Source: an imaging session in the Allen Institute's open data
# One rewarded neuron and the chorus around it

In this session a mouse earned water through the activity of a single neuron in its motor cortex. The strongest pattern in the recording belonged to other cells. Six of them rose and fell almost as one, and will be called the chorus. The chorus was mostly quiet at rest, stayed on through the first minutes of the task, and then broke into bouts about ten seconds apart.

During trials, the rewarded neuron fired mainly on the rising edge of these bouts, about 0.3 s behind the chorus. The cue that opened each trial had little immediate effect on either. Between trials the neuron could leave the chorus behind, and once it stayed active for 20 s, postponing the next chance of water. Success here seems to have rested on a broad surge of activity, only loosely timed to the trial, that often, but not always, carried the chosen cell along.

## The circuit and the task

The upper layers of motor cortex combine input from the thalamus and other cortical areas and pass it to the deeper neurons that command movement. Local inhibitory cells shape this traffic, and many of them follow the animal's arousal. A brain-computer interface gives one cell in this network an artificial consequence, and so asks how the brain can find and drive that cell.

The mouse was an eight-month-old female, imaged 120 µm deep in primary motor cortex, near the top of layer 2/3. She carried a transgenic calcium indicator and the light-gated channel ChRmine under the control of a glutamatergic driver, Slc17a6-Cre. She had also received a virus that expresses the indicator jGCaMP8s in neurons generally. The 27 hand-picked cells may therefore include both excitatory and inhibitory neurons. Activity is given as ΔF/F, the percentage by which a cell's fluorescence exceeded its resting floor.

After nearly four minutes of recorded rest came 109 trials in 19 minutes. A sound opened each trial. The brighter the chosen cell, called the conditioned neuron, the faster a water spout approached. The spout had to travel 6 mm within 10 s, and after a reward the next trial waited for the neuron to quieten. The mouse succeeded on 93 trials. The neuron's trace, passed through a fitted version of the spout's rule, reproduces the outcome of 108 of the 109 trials, with a median timing error of 0.1 s on successes.

In other mice on this task, the conditioned neuron typically becomes more active within tens of trials while most of its neighbours change little (Daie et al., 2026, bioRxiv preprint). This session followed that course only for a while.

## Six cells share one signal

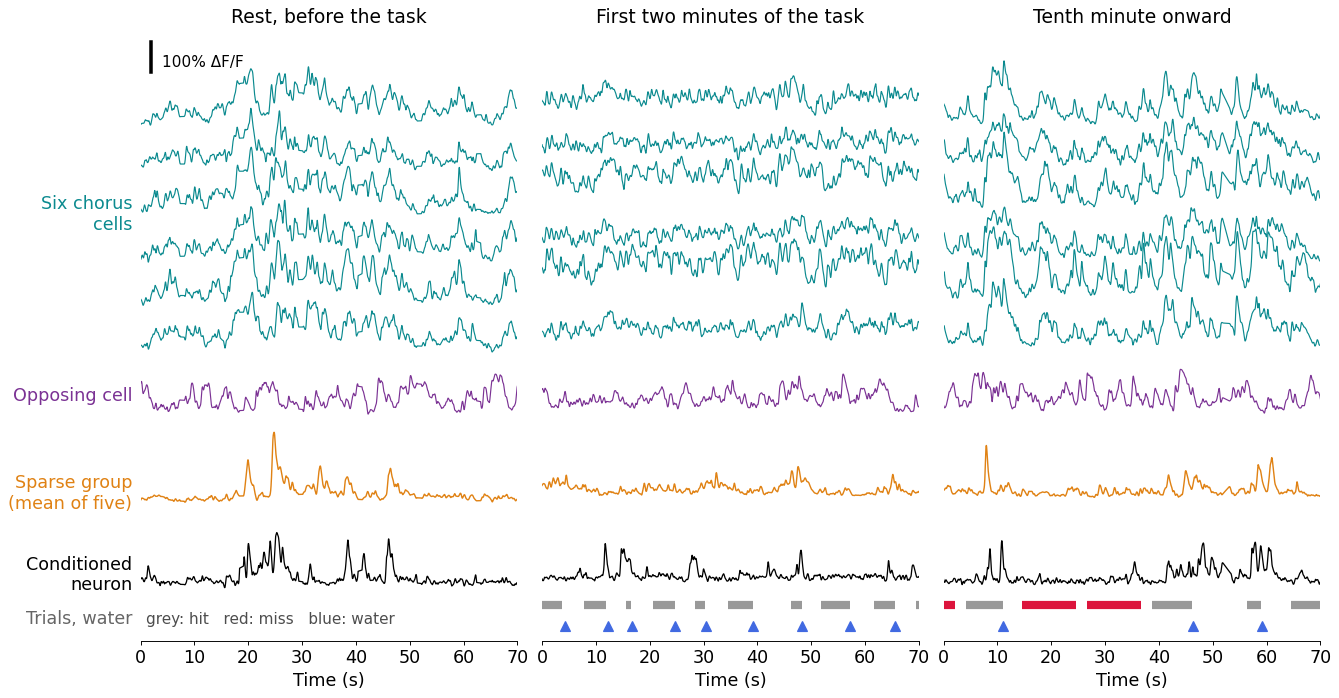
The traces show three 70-second stretches. The chorus cells fluctuated continuously, with none of the long silences and isolated transients of their sparser neighbours. Their correlations with one another averaged 0.82 during the task and 0.91 at rest, whereas the median pair of cells in the task reached 0.19. Several other cells followed the chorus more loosely. One opposing cell tended to do the reverse, correlating with it at −0.32 in the task and −0.52 at rest.

A second set of five cells, the sparse group, produced occasional large events together. They correlated at 0.57 with one another, and their average at only 0.31 with the chorus. Six further cells were soloists: the rest of the population predicted less than 15% of their variance in held-out data, against 74–86% for chorus cells and 32% for the conditioned neuron.

These alliances existed before the first trial. Across all pairs of cells, the pattern of correlations at rest matched that in the task at 0.91.

A background glow from surrounding fibres is an unlikely source of the chorus. Between its weakest and strongest moments, each member brightened 1.7- to 2.0-fold, while the baselines of eight sparsely active cells changed by only −2% to +12%. Movement is a more serious rival. The chorus correlated at 0.57 with small shifts of the brain in depth, of about 2 µm or less. Discounting this motion, which was measured only every four seconds, lowered the members' correlation just from 0.82 to 0.71. The likeliest reading is that the cells were really active when the mouse stirred.

The chorus probably reflects a common input tied to arousal or movement. Other work shows that inhibitory subtypes in the upper layers of visual cortex have characteristic relations to brain state (Bugeon et al., 2022, Nature), and that interneurons expressing the peptide VIP help couple other cortical neurons to that state (Sabri and Batista-Brito, 2024, Frontiers in Cellular Neuroscience). Shallow depth, continuous activity and tight synchrony would all suit interneurons. That identity is a guess.

## The conditioned neuron met a harder task, then slipped

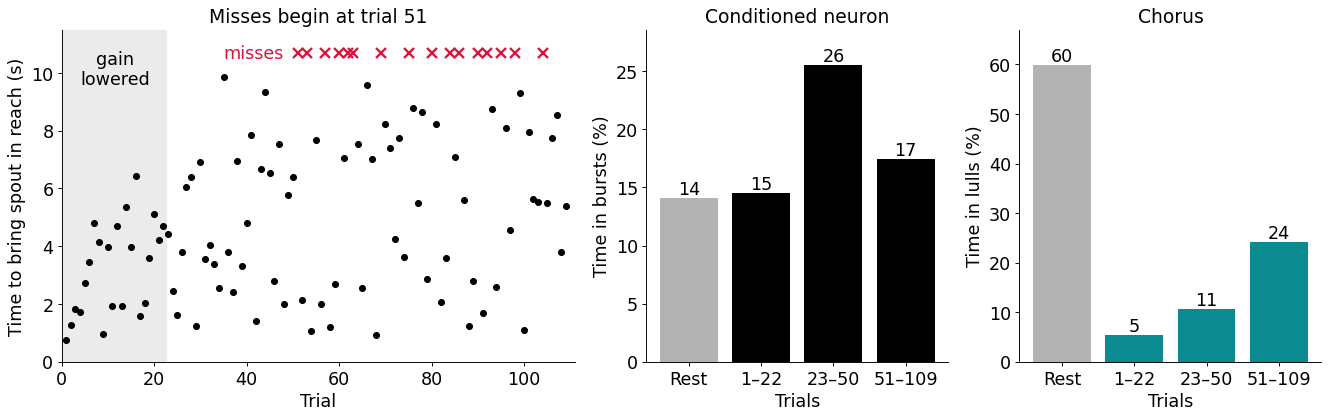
At first the task demanded almost nothing. The neuron's baseline fluorescence sat just above the level that moved the spout, so the spout crept forward even when the cell showed no clear activity. Nine of trials 2–16 were won without a single burst, meaning a rise above about 65% ΔF/F. By trial 23 the experimenter had lowered the gain, the spout speed bought by a given brightness, 5.5-fold in three steps. It then stayed fixed.

The neuron became more active as the demand grew. It had spent 14% of the rest period in bursts, and 15% of the time during trials 1–22. That average hides a quiet spell, 5% in trials 3–16, followed by a rise from about trial 17. During trials 23–50 bursts filled 26% of the time. Within trials, bursting rose from 10% to 19%, partly because a harder trial needs more bursting before it can end. It also rose between trials, from 18% to 33%, when it could not move the spout. All 28 of these harder trials succeeded, whereas the neuron's activity in trials 1–22 would have won about three-quarters of them, and its resting activity about half.

The improvement did not last. From trial 51 onward, with the rule unchanged, 16 of 59 trials failed. Bursting fell back to 17% overall and 11% within trials, although the trial-by-trial decline is only borderline (p = 0.05). Ten misses contained no burst, and the other six held less than 0.7 s of bursting each.

Fewer bursts were not the only cause. Just before the first miss, the neuron's baseline dimmed by 4–5%, to about the level at which the spout began to move, and this weakened the free creep. Restoring the loss would have rescued roughly half of the 16 misses, with estimates ranging from four to nine. Several other cells dimmed similarly, so this part of the decline may be optical rather than neural. The mouse had not lost interest in water. She made about eight licks in the first second of a reward both at the start and at the end.

The temporary rise could be the rapid learning described in other mice. Because it came with a harder task and then faded, it could equally be extra effort applied through existing connections.

## The chorus changed from steady activity to bouts

The chorus began the task in a sustained high state. Lulls, in which its average fell below 50% ΔF/F, filled 60% of the rest period but only 5% of trials 1–22. They then returned, filling 11% of the time in trials 23–50 and 24% thereafter.

This was more than a general fading. Between the first and last of these task periods the mean barely changed, from 92% to 85% ΔF/F. The troughs sank from 55% to 28% while the peaks climbed from 130% to 147%, and the swings widened in all six cells. Late bouts, spells above 100% ΔF/F, lasted a median of 3.4 s and began a median of 10 s apart. They were irregular, with the middle half of intervals spanning 7 to 13 s.

That spacing resembles the length of a trial, but the bouts were not simply echoes of trial events. Cue and reward times predicted only 19% of the chorus's late variance, and 12 of the 16 missed trials contained a bout even though no water came.

A plausible explanation is that the mouse passed from steady alertness to alternating effort and pause. In sensory tasks, mice perform best when arousal and movement are intermediate and steady (Hulsey et al., 2024, Cell Reports). Here, too, the unsteady period was the one with misses. But both developed with time on task, and one session cannot show that either caused the other.

## Within trials, the population moved first

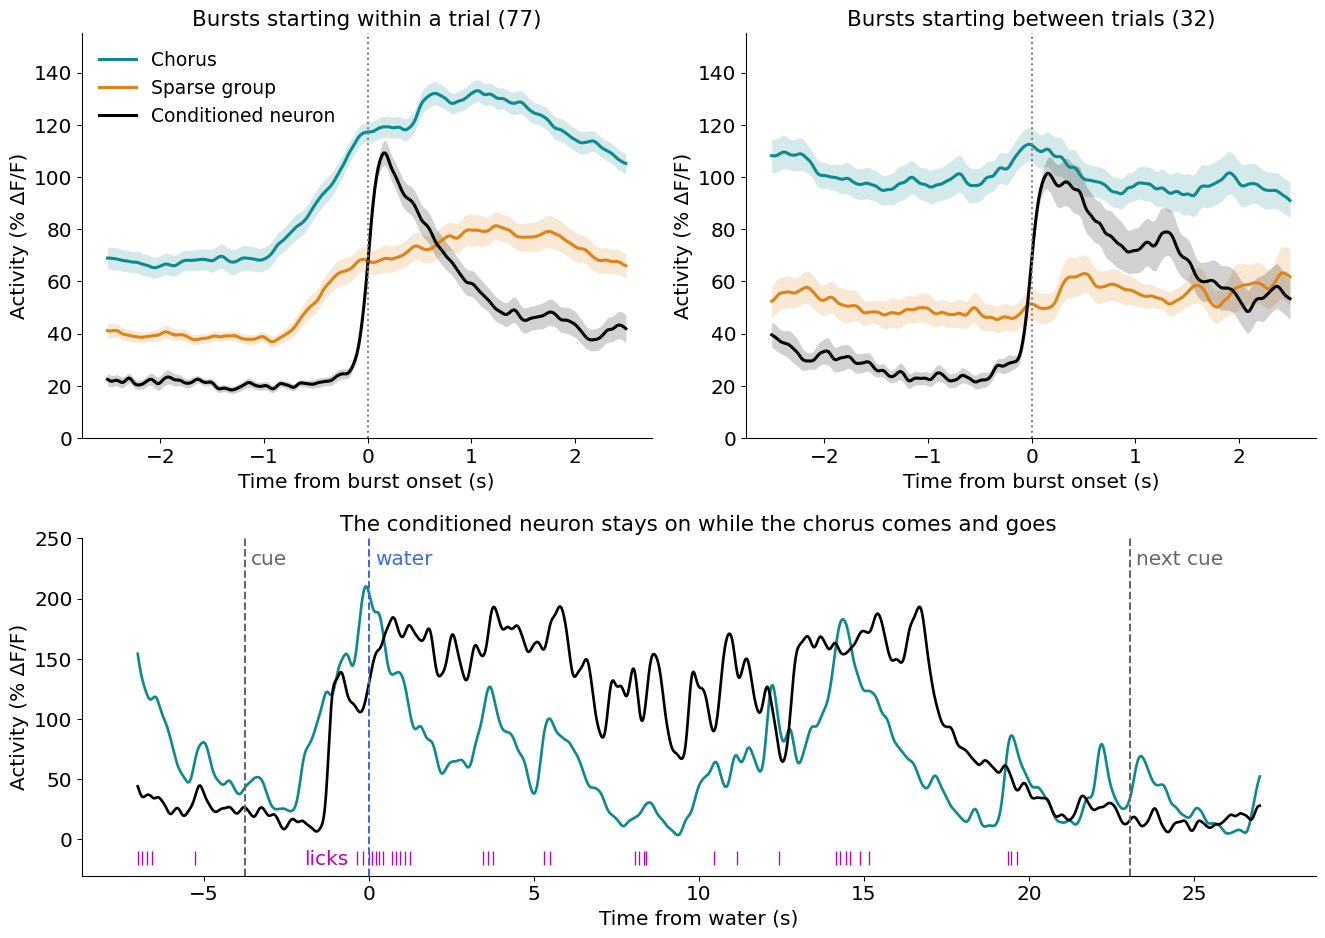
The upper panels show mean activity, with standard errors, around the start of the conditioned neuron's bursts. For the 77 bursts that began during a trial, 24 of the other 26 cells rose significantly as well, although in about four the rise could be background glow. The chorus climbed from 68% to 124% ΔF/F. It began rising about 0.7 s before the burst and reached half height 0.3 s ahead of the conditioned neuron (95% interval, 0.2–0.4 s). The sparse group led by a similar margin.

This order matters, because an approaching spout is itself a stimulus. The spout accelerated only after the burst began, so its rush cannot have started the surge. Nor is the conditioned neuron likely to have ignited neighbours that were already rising. Within trials it was bursting for 28% of the time that the chorus was in a bout, and for 3% of the time that the chorus was in a lull, a gap never reached when the two traces were shifted at random. The link was still fallible: 15 of 62 late bouts passed without a burst.

The cue did not launch these surges directly. It was followed by a flicker in the chorus, about a tenth the size of a surge, but averaged over half a second none of the 27 cells changed significantly. Only two responded briefly to the spout's withdrawal just beforehand, and none marked the moment at which a missed trial ran out. The bouts did keep loose time with the trials. From trial 23 onward, 42 began between two and five seconds after a cue, where chance would give 28, and few began sooner.

The conditioned neuron's activity was scarcely better placed after the cue than at any other time. Imaginary trials started at arbitrary moments would have succeeded 94% of the time in the middle period and 70% late on, against the real 100% and 73%. Some of this indifference may reflect selection, since conditioned neurons in this task are chosen for weak cue responses (Daie et al., 2026).

The probable mechanism is a shared drive, perhaps accompanying a movement, that arrives after a variable delay. The mouse might set that delay herself or be prompted by the creeping spout. Continuously active cells would report the drive as soon as it began. The conditioned neuron, if further from its firing threshold, would join abruptly once the drive had grown large enough.

## Between trials, the neuron could run on its own

The 32 bursts that began between trials were just as large, averaging 87% ΔF/F over their first second against 84% within trials. Yet only four other cells rose significantly with them, and the chorus hardly moved, from 98% to 102%. Part of the contrast arises because the chorus was still high from the reward and would otherwise have been falling. Measured against comparable moments without a burst, it gained about 20 percentage points between trials and 55 within them. The coupling was thus weaker, though not absent.

The neuron was also sometimes slow to stop. Its typical burst lasted 1.2 s, but six episodes, allowing dips of a second or two, lasted 10 to 22 s. The longest in the short rest recording was 7 s. All six began just before a reward, as any long burst within a trial must, and continued far beyond it. In the example in the lower panel, the cell stayed above burst level for 19.6 s without a break, while the chorus twice sank into deep lulls. The next cue came 23 s after the water, where the usual wait was 3.7 s.

This overrun earned nothing and cost time. All six episodes fell within the first 74 trials. Their repeated peaks indicate continued firing, since a single calcium transient in this cell faded within a second or two.

The neuron therefore seems to have a source of drive that the chorus does not share. It might follow a held posture or a particular mouth movement, and the mouse did lick intermittently during all six episodes. Recurrent excitation among unrecorded cells is another possibility.

## The late growth was in the neighbours

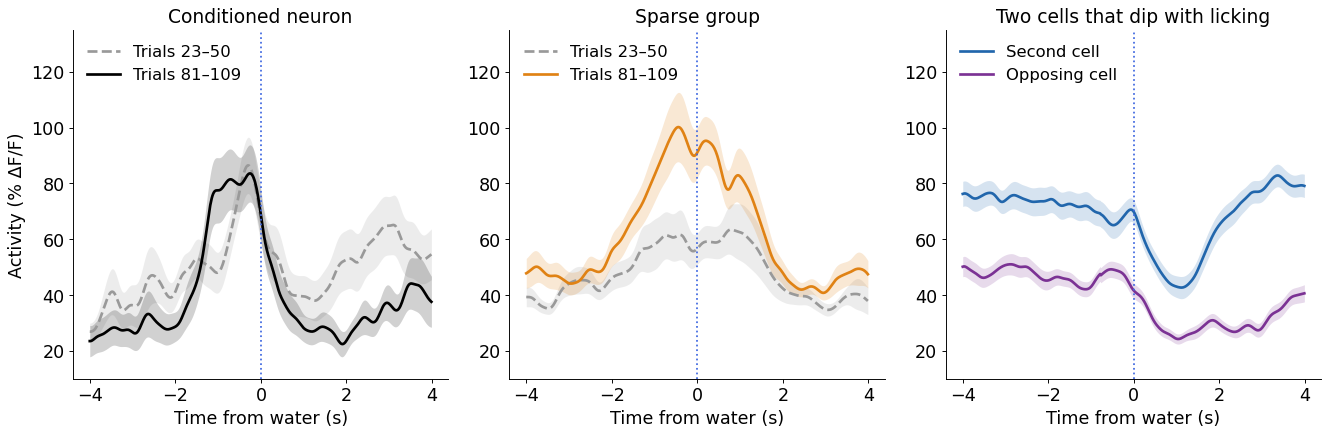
Averaged over rewards, 25 of the 27 cells were above their usual level in the last second before water. At a typical single reward the count was 19, against 10 at an arbitrary moment. What grew over the fixed-gain trials was the part played by some of the cells that had no control over the spout.

The sparse group's activity in that second rose from 59% ΔF/F in trials 23–50 to 94% in trials 81–109 (rank correlation with trial number 0.44, p < 0.001). All five members increased, and the trend survived allowance for drifting baselines. The conditioned neuron went from 70% to 80%, with no reliable trend, and ranked 18th of the 27 cells for growth. Its value is partly pinned by the task, because every success requires the same spout travel. The sparse group had no such constraint, and its extra activity did not prevent the late misses.

The brain also moved more as the session went on. Its sideways jitter grew from about 0.3 to 1.2 µm. Allowing for motion halved the sparse group's trend and left it statistically uncertain (p = 0.10). These cells may therefore belong to a body movement that the mouse made more and more forcefully. Because reward follows the whole surge, anything that accompanies a successful burst can be reinforced with it. That would be a neural form of superstition, though growing restlessness would look much the same.

## Two cells dipped when the mouse drank

Only two cells stayed out of the rise before reward: the opposing cell and a second, continuously active cell that was almost unrelated to the chorus. Both dimmed once drinking began, losing 15% and 17% of their fluorescence and reaching a minimum after about 1.1 s. The second cell recovered within about three seconds, and the opposing cell more slowly. The second cell's dip was already near full size in the early trials, when the brain moved least, which argues against a simple shift of the image.

For that cell, water was apparently not required. It dipped roughly four-fifths as much during 35 bouts of unrewarded licking, and so appears to follow the act of licking more than its outcome. The opposing cell dipped about half as much in those bouts, but that evidence is marginal. Local inhibition recruited by mouth movements, or the withdrawal of an input that sustains these cells during waiting, could produce the dip. Their opposite sign also shows that the surge around reward was not a uniform brightening of the image.

## What this session leaves open

These results describe one mouse and a small, chosen sample, so the fractions are not a census of motor cortex. Body movement and pupil size were not available, which leaves arousal and action unseparated.

One circumstance is peculiar to the day. The experimenter noted using a blue light for pupil tracking and that activity "increased a lot". The chorus did leap upward about 20 s before the rest recording ended, but the time at which the light came on is unknown. The light could have aroused the mouse or, more speculatively, reached the ChRmine in her cortex. The step from rest to task therefore cannot be credited to the task alone, and a waning response to the light could have helped the lulls return. The order of events around each burst does not depend on that comparison.

